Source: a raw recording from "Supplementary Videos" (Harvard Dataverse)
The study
The authors compare multicellular spheroids in 3D matrices that are either elastic or viscoelastic (stress-relaxing), and also run computer simulations of tissues in such matrices. The archive names neither cells nor material; human MCF10A breast epithelial cells in alginate hydrogel are inferred from recall of the paper, not verified.

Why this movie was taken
It is the viscoelastic example of a two-movie pair; the elastic panel, a different spheroid, is treated as the reference. The image is greyscale and appears to be transmitted light, with no fluorescent marker described, so brightness does not report a specific molecule. It shows one spheroid in one plane, so parts above or below focus may be blurred or missed. There are 123 frames, 20 min apart, from 00:00 to 40:40 (read as hours:minutes; the clock is printed on the other panel and assumed to apply here). Time since embedding, matrix stiffness and pixel size are unknown, and no stimulus is recorded. The source video is compressed, with contrast unchanged. The record does not identify the other dark or bright objects in the field.

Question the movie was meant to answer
How do the size, outline and surroundings of a spheroid in a viscoelastic matrix behave over about 40 h, if they change at all?

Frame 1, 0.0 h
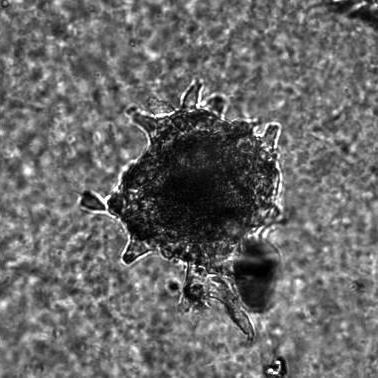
The system is a cluster of probably epithelial cells, held together by cell–cell adhesions and enclosed on all sides by a gel. In other spheroids, growth and division push outward, actomyosin tension and cadherin junctions tend to round the surface, and cells that grip the matrix can extend actin-driven protrusions and pull themselves out. The gel sets how far any of this gets: an elastic network stores the stress and pushes back, whereas a stress-relaxing one rearranges, so slow, sustained forces can open space. The movie asks whether the cells use that freedom over 40 h to expand or break their outline.

This spheroid has already lost its smooth boundary. Its body is thick and cell-dense enough to block most of the light, and about eight projections leave it on nearly every side. Most are short, blunt or tapered, probably single cells or parts of them. The longest, on the lower side, is a slender spindle with a broad base, perhaps a cell or small strand moving outward. So invasion probably began before filming, although one frame cannot show whether these projections are advancing, holding or retracting. The smooth dark body beside that spindle is unidentified; it could be an out-of-focus cell cluster or a foreign object.

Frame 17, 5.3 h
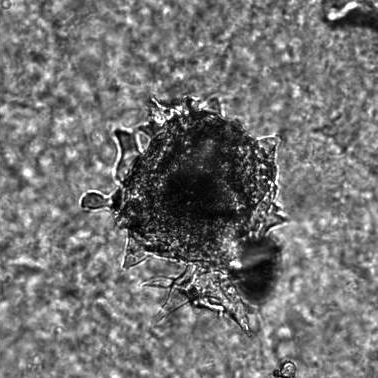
The spheroid is remodelling its edge with little net growth: individual cells extend and withdraw protrusions while the main body keeps about the same width and the outline covers only about 3% more area. Along the top, the tall projections shorten into a low, ruffled fringe; one lengthens until about 3.7 h before shrinking too. The upper-left projection withdraws, while on the neighbouring flank a new one appears by 2.7 h and thickens into a broad arm. Above the unidentified dark body, a round bleb at 1.0 h gives way to a pointed process by 2.0 h. This turnover within hours probably reflects actin-driven extension opposed by actomyosin contraction, with only some adhesions to the gel holding.

The lower spindle creeps outward until 2.7 h, but its tip then rounds into a bleb at 3.0–3.7 h and pulls back before sharpening again, so it makes no lasting advance. Cortical tension probably won briefly when the tip lost its grip. Its base meanwhile spreads into a many-pronged group, with thin new branches by 5.3 h, perhaps cells probing other directions. The left-hand projection persists as a rounded bulb on a narrow neck, still attached. So far the cells explore the gel rather than escape into it.

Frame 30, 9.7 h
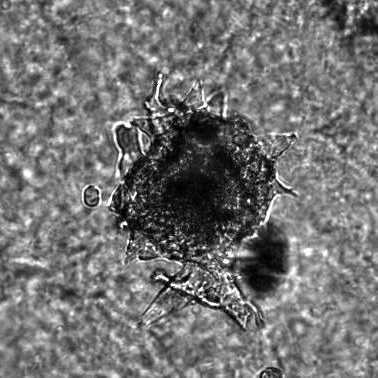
A cell at the spheroid's edge now probably divides. The left-hand bulb keeps its narrow neck and turns angular by 8.3 h, then becomes a smooth sphere at 9.0 h with a clear gap behind it. A furrow crosses it at 9.3 h, giving two similar lobes, and at 9.7 h they still sit together as an oval with an oblique line between them. Rounding followed by cleavage within 20 min fits mitosis, although no chromosomes are visible and a constricting fragment remains possible. In cultured epithelia, a rounding mitotic cell can push itself out of tight confinement before it divides [PMC4696517]. The gap therefore looks like part of division rather than migration; the pair has not moved farther out by 9.7 h.

Elsewhere protrusion dominates again. The top fringe regrows into several spikes, the upper-right point lengthens by about 7 h and then broadens into a wedge, and a stub below it at 8.3 h becomes a slender process. The process beside the dark body withdraws, leaving a smoother edge, while the dark body itself has edged slightly outward. The lower group lasts and broadens, its straight prongs reaching slightly farther, probably because these cells hold the gel more firmly. The main body has not clearly enlarged, although the protruding margin has.

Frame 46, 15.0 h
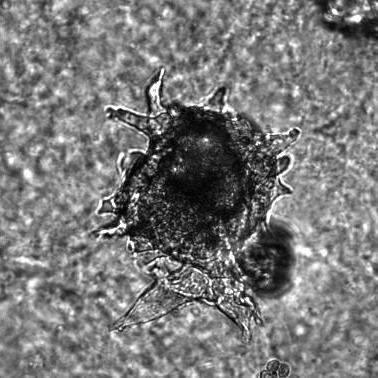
The spheroid keeps the cell that rounded up outside its edge. By 10.0 h a pointed link joins the rounded piece to the flank, and by 10.3 h it sits attached as a bulb that then flattens into the margin. Daughter cells of cultured epithelia can likewise rejoin their neighbours after dividing outside confinement [PMC4696517]. Only one profile is visible here, however, so a second daughter may lie above or below it, or the cleavage may not have completed.

Protrusions now become fewer and sturdier in places. The middle top spike withdraws by 13.3 h, while its left neighbour later thickens; the broad upper-left arm collapses to a low lobe as a longer process extends just above it. A rounded lobe also emerges on the right flank. At the lower-left, the straight prongs become one broad, tapered extension, advancing until about 13.3 h and then holding, while its base fills toward the body. Firm adhesions probably let actin push and traction accumulate there.

The body has not clearly widened, but its rim looks more translucent around the dark core, perhaps because marginal cells are spreading and thinning. The neighbouring dark body gains granular texture only on its spheroid-facing side, while its far edge stays smooth and blurred, so spheroid cells may be overlying it; its own identity stays open.

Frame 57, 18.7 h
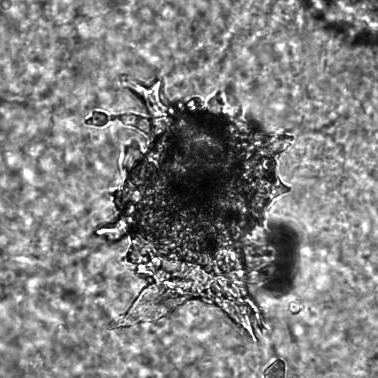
The spheroid's leading cells change shape more than they advance, but one small cell probably leaves the margin. At 18.0–18.3 h a thin, lens-shaped body lies against the lower-right prongs, just below the dark neighbour; by 18.7 h it has rounded, with a clear gap behind it. It may be a spheroid cell that let go, or one entering from another plane.

The upper-left process lengthens, and from about 16.3 h its tip swells into a bulb, joined by 18.7 h through a narrow neck. A cell body squeezing outward or a contracting tip could produce this; after the earlier left-hand bulb returned, the shape alone does not mean escape. The spike above it shortens around a rounded swelling by 16.3 h, then forks by 18.0 h, probably as actin growth restarts in two directions.

Other grips fail: the rounded right lobe sinks back by 16.3 h and a small left-flank projection flattens by about 18.3 h. The two lower extensions barely advance, consistent with lasting anchorage.

The dark core loses its sharp boundary while keeping its width, perhaps through cell rearrangement or a focus change. The neighbouring body turns streaked toward the spheroid but smooth on its far side; spheroid cells may be spreading across it.

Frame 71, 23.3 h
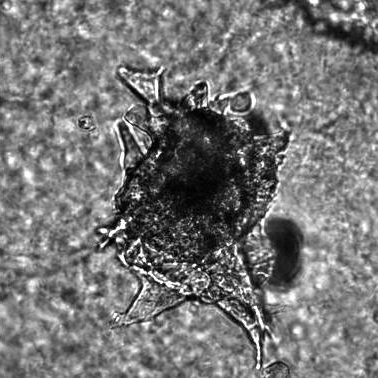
The spheroid now loses a piece at its upper left. The neck behind the bulb thins by 20.3 h; by 21.0 h a clear gap separates them and the stalk has recoiled into a rounded lobe, as if tension broke the link. The freed piece becomes lumpy and two-lobed, then small and granular, without travelling far, so it is probably a dying cell or fragment rather than an invader, although the earlier left-hand bulb's return urges caution.

The small cell that parted from the lower-right prongs behaves differently. It puts out short, changing protrusions and travels about half a spheroid width away in just over 4 h, leaving the field by 23.3 h. That is persistent single-cell migration through or across the gel; if it came from the spheroid, it is the clearest individual escape so far.

The lower-right extension also advances: after about 21 h its prongs narrow into one slender process that reaches a separate cell-like body below, with contact uncertain. Adhesions here probably hold while actin pushes forward.

Above, the forked spike's prongs become bridged by a thin sheet, a pointed arm rises on the upper-left flank, and rounded lobes bulge from the top. The right-flank spike withdraws by 21.0 h. The main body still keeps its width.

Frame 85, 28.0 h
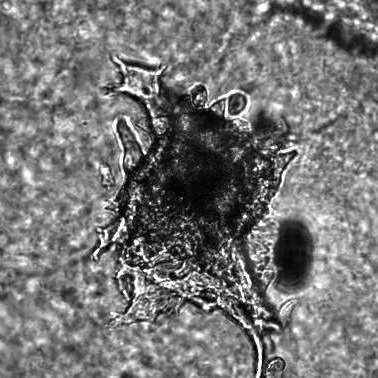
The spheroid now sends cells outward collectively: the lower-right process thickens and reaches beyond the imaged field, while cell-rich material fills its base and builds a blunt second front by 27.3 h. Probably a leading cell holds the gel and neighbours follow through intact junctions. From the strand's flank below the dark body, hair-like processes at 23.3–26.3 h give way to a small rounded lobe by 26.7 h and a thin crescent by 28.0 h, perhaps probing extensions followed by a spreading edge. Beside it, the streaked zone widens and the dark body shifts outward. Spreading cells may be displacing it, but the gel texture beyond does not shift outward with it, so pushing is not shown.

The freed upper-left piece leaves a tiny speck behind, changes shape and moves along the flank, faster after 25.7 h, ending closer to the spheroid. That makes a living, motile cell likelier than the dying fragment I proposed.

The upper-left sheet gains a third prong, its inward-curved edges suggesting tension between adhesions. A new point grows on the right flank as the corner above recedes; one top lobe shrinks, then rounds again. The lower-left tip holds, and from about 26.3 h a separate finger grows down beside it. The core has not clearly widened.

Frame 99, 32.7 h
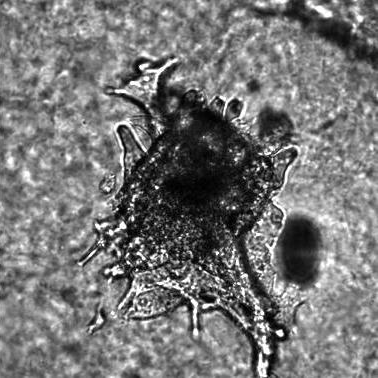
The spheroid now enlarges its footprint by spreading cells from its margin while the core keeps its width. Beside the dark neighbour, the streaked zone resolves into a thin sheet with cell-like outlines and a sharp free edge, and a faint fan spreads below it. The neighbour shifts outward as this edge advances. Contact permits pushing, but the neighbour was already drifting outward before the sheet formed, so the sheet is not shown to be the cause.

The lower-right strand broadens and turns granular where it leaves the field, probably as followers join its leader; the second front's prong extends, then retracts by 32.7 h. Along the lower edge, a stub at 29.7 h becomes a slender process, and another lengthens on the left flank.

Tension appears to cost some grips. At the lower left, the separate finger that grew down beside the older sheet passes the sheet's tip by 31.0 h and develops a side spur by 32.3 h. Its middle is gone by 32.7 h, leaving an angular outer piece apart while the stump draws back, as if a loaded process snapped but its end still held the gel. The upper-left sheet's outer edge crumples at about the same time. The freed upper-left piece stops travelling after about 28.7 h and rounds up, so its motility was at most brief.

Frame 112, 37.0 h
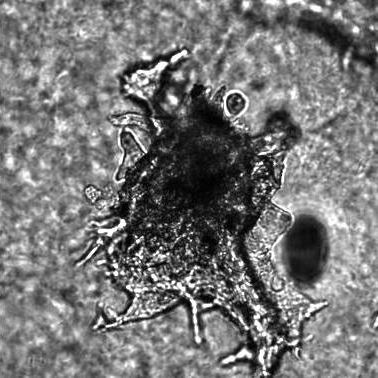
The spheroid keeps widening its footprint from below, and its invading strand now branches rather than simply lengthening. Side prongs appear on both flanks of the lower-right strand at about 33.3–34.3 h and thicken by 36 h, while the neighbouring fan draws into a pointed process; several leading cells probably now pull in different directions. The sheet beside the dark neighbour pushes out an angular corner, and the neighbour shifts slightly outward again.

The separated lower-left piece rejoins. It stays angular until 34.0 h, then rounds into a ball by 34.7 h, probably as its grip fails and cortical tension takes over. Meanwhile the sheet extends a thin edge to it, and after contact the piece spreads again from about 35.3 h while that edge thickens into an inward-curved, probably tensed border. The connection was therefore probably re-formed, though a link out of focus cannot be excluded.

Elsewhere grips turn over. The upper-left sheet loses its left prong by 35.7 h and compacts, while a new process extends below it. The right-flank corner withdraws as textured material bridges toward the blurred upper-right body. One top lobe rounds, elongates, sinks and rounds again without visibly dividing, suggesting fluctuating cortical contraction. The freed upper-left piece drifts outward, lumpy and granular, with small beads between it and the flank at about 36 h, leaving its viability uncertain. The core has not clearly widened.

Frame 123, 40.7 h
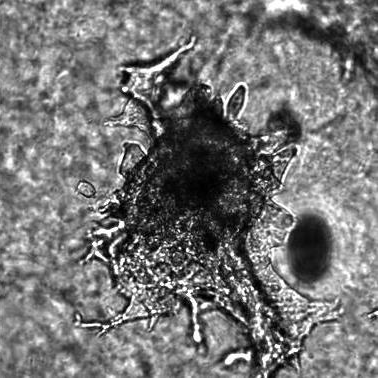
The spheroid ends the movie still spreading from its margin, now with edges pulled taut between fewer, longer anchors. The lower-right fan lengthens into paired prongs by 38.7 h, and its sides draw into smooth inward curves, probably where contractile tension spans adhesions to the gel. Beside the dark neighbour, the sheet divides by 39.3 h into an angular upper lobe and a crescent-edged lower part. The neighbour still shifts slightly outward although the crescent edge has drawn away from it, so this lower part, at least, is not pushing it directly.

The lower-left tip advances mainly before about 39.7 h while the sheet behind it narrows to a cord. The upper-left sheet pulls straight along its outer edge, and the process below broadens into a web. A right-flank point regrows as a left-flank leg retracts. The round top lobe elongates without visible daughters, again favouring shape change over division. The freed piece becomes a smooth oval, its viability still unclear.

Over 40 h the visible footprint grew by roughly three-quarters through protrusion and collective spreading, an underestimate because the lower strand leaves the field, while the dark core widened by less than about 5% in this plane.

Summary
The spheroid is a cohesive, probably epithelial cell cluster whose marginal cells push, grip and pull on the surrounding gel. Presumably actin extends the protrusions, adhesions anchor some of them, and contraction withdraws or tightens the rest. At 0 h it already carried about eight projections. Until about 10 h these mostly turned over. A left-hand bulb rounded up outside the edge at 9.0 h, was cleft in two at 9.3 h and had rejoined by 10.3 h, probably a division at the margin. From about 10 to 19 h, fewer and sturdier extensions persisted, especially below. A small cell parted from the lower flank at 18.0–18.7 h and migrated out of the field by 23.3 h; a piece shed at the upper left by 21.0 h never clearly invaded. From about 21 h the lower-right extension advanced; by 28.0 h it was a thick strand leaving the field, apparently filled by following cells. From 28 to 40.7 h thin sheets spread along the lower and right margins, the strand branched, and edges became inward-curved between anchors. The dark core kept its width, so the spheroid changed mainly by marginal, largely connected spreading.

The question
Partly answered. The visible footprint grows steadily, by about 11% at 9.7 h, a third at 23.3 h and three-quarters at 40.7 h, an underestimate once strands leave the field; the dark core widens by less than about 5% in this plane. The outline becomes more irregular, first by protrusion turnover (0 and 9.7 h), then by lasting strands and sheets (23.3, 32.7 and 40.7 h). Nearby, the dark body drifts outward throughout, but the gel texture beyond it does not move outward with it; small background shifts are mixed with drift, so gel strain is not resolved. In the paired elastic movie, a different spheroid stays smooth and rounded, without protrusions, while broadening by roughly a fifth. That contrast fits a matrix effect, but one spheroid of each, this one already protruding at the start, cannot show that viscoelasticity is the cause, nor give volume, division rate or onset of invasion.

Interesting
First, the left-hand bulb's rounding, cleft and return (9.0–10.3 h) suggest that a marginal cell left its neighbours to divide and then rejoined, as cultured epithelia can do under confinement [PMC4696517]. Confidence is moderate, because only one profile is seen afterwards. Chromosome and membrane labels would test it.

Second, lasting invasion is lopsided: lower extensions become strands and sheets, while the top keeps short lobes. Early anchors may recruit followers, or the gel may be locally softer; the asymmetry is clear in this plane, its cause is not. Three-dimensional imaging with nuclear and actin labels, local stiffness mapping and ablation of leading cells would separate these.

Third, the dark neighbour moves outward by about 0.3 spheroid widths over 40 h. The drift starts in the first hours, before any sheet lies beside it, and quickens modestly after about 20 h as the sheet spreads. Pushing by cells is possible with low confidence; it could move itself or be carried from another plane. Embedded beads and contractility inhibition would test this.

Fourth, a blurred dark body lies at the upper-right margin at 23.3 h and sits farther out at 32.7 and 40.7 h, with textured material between it and the spheroid at the end. It may be a cell group leaving in another plane, with low confidence; z-stacks and lineage labels would tell.

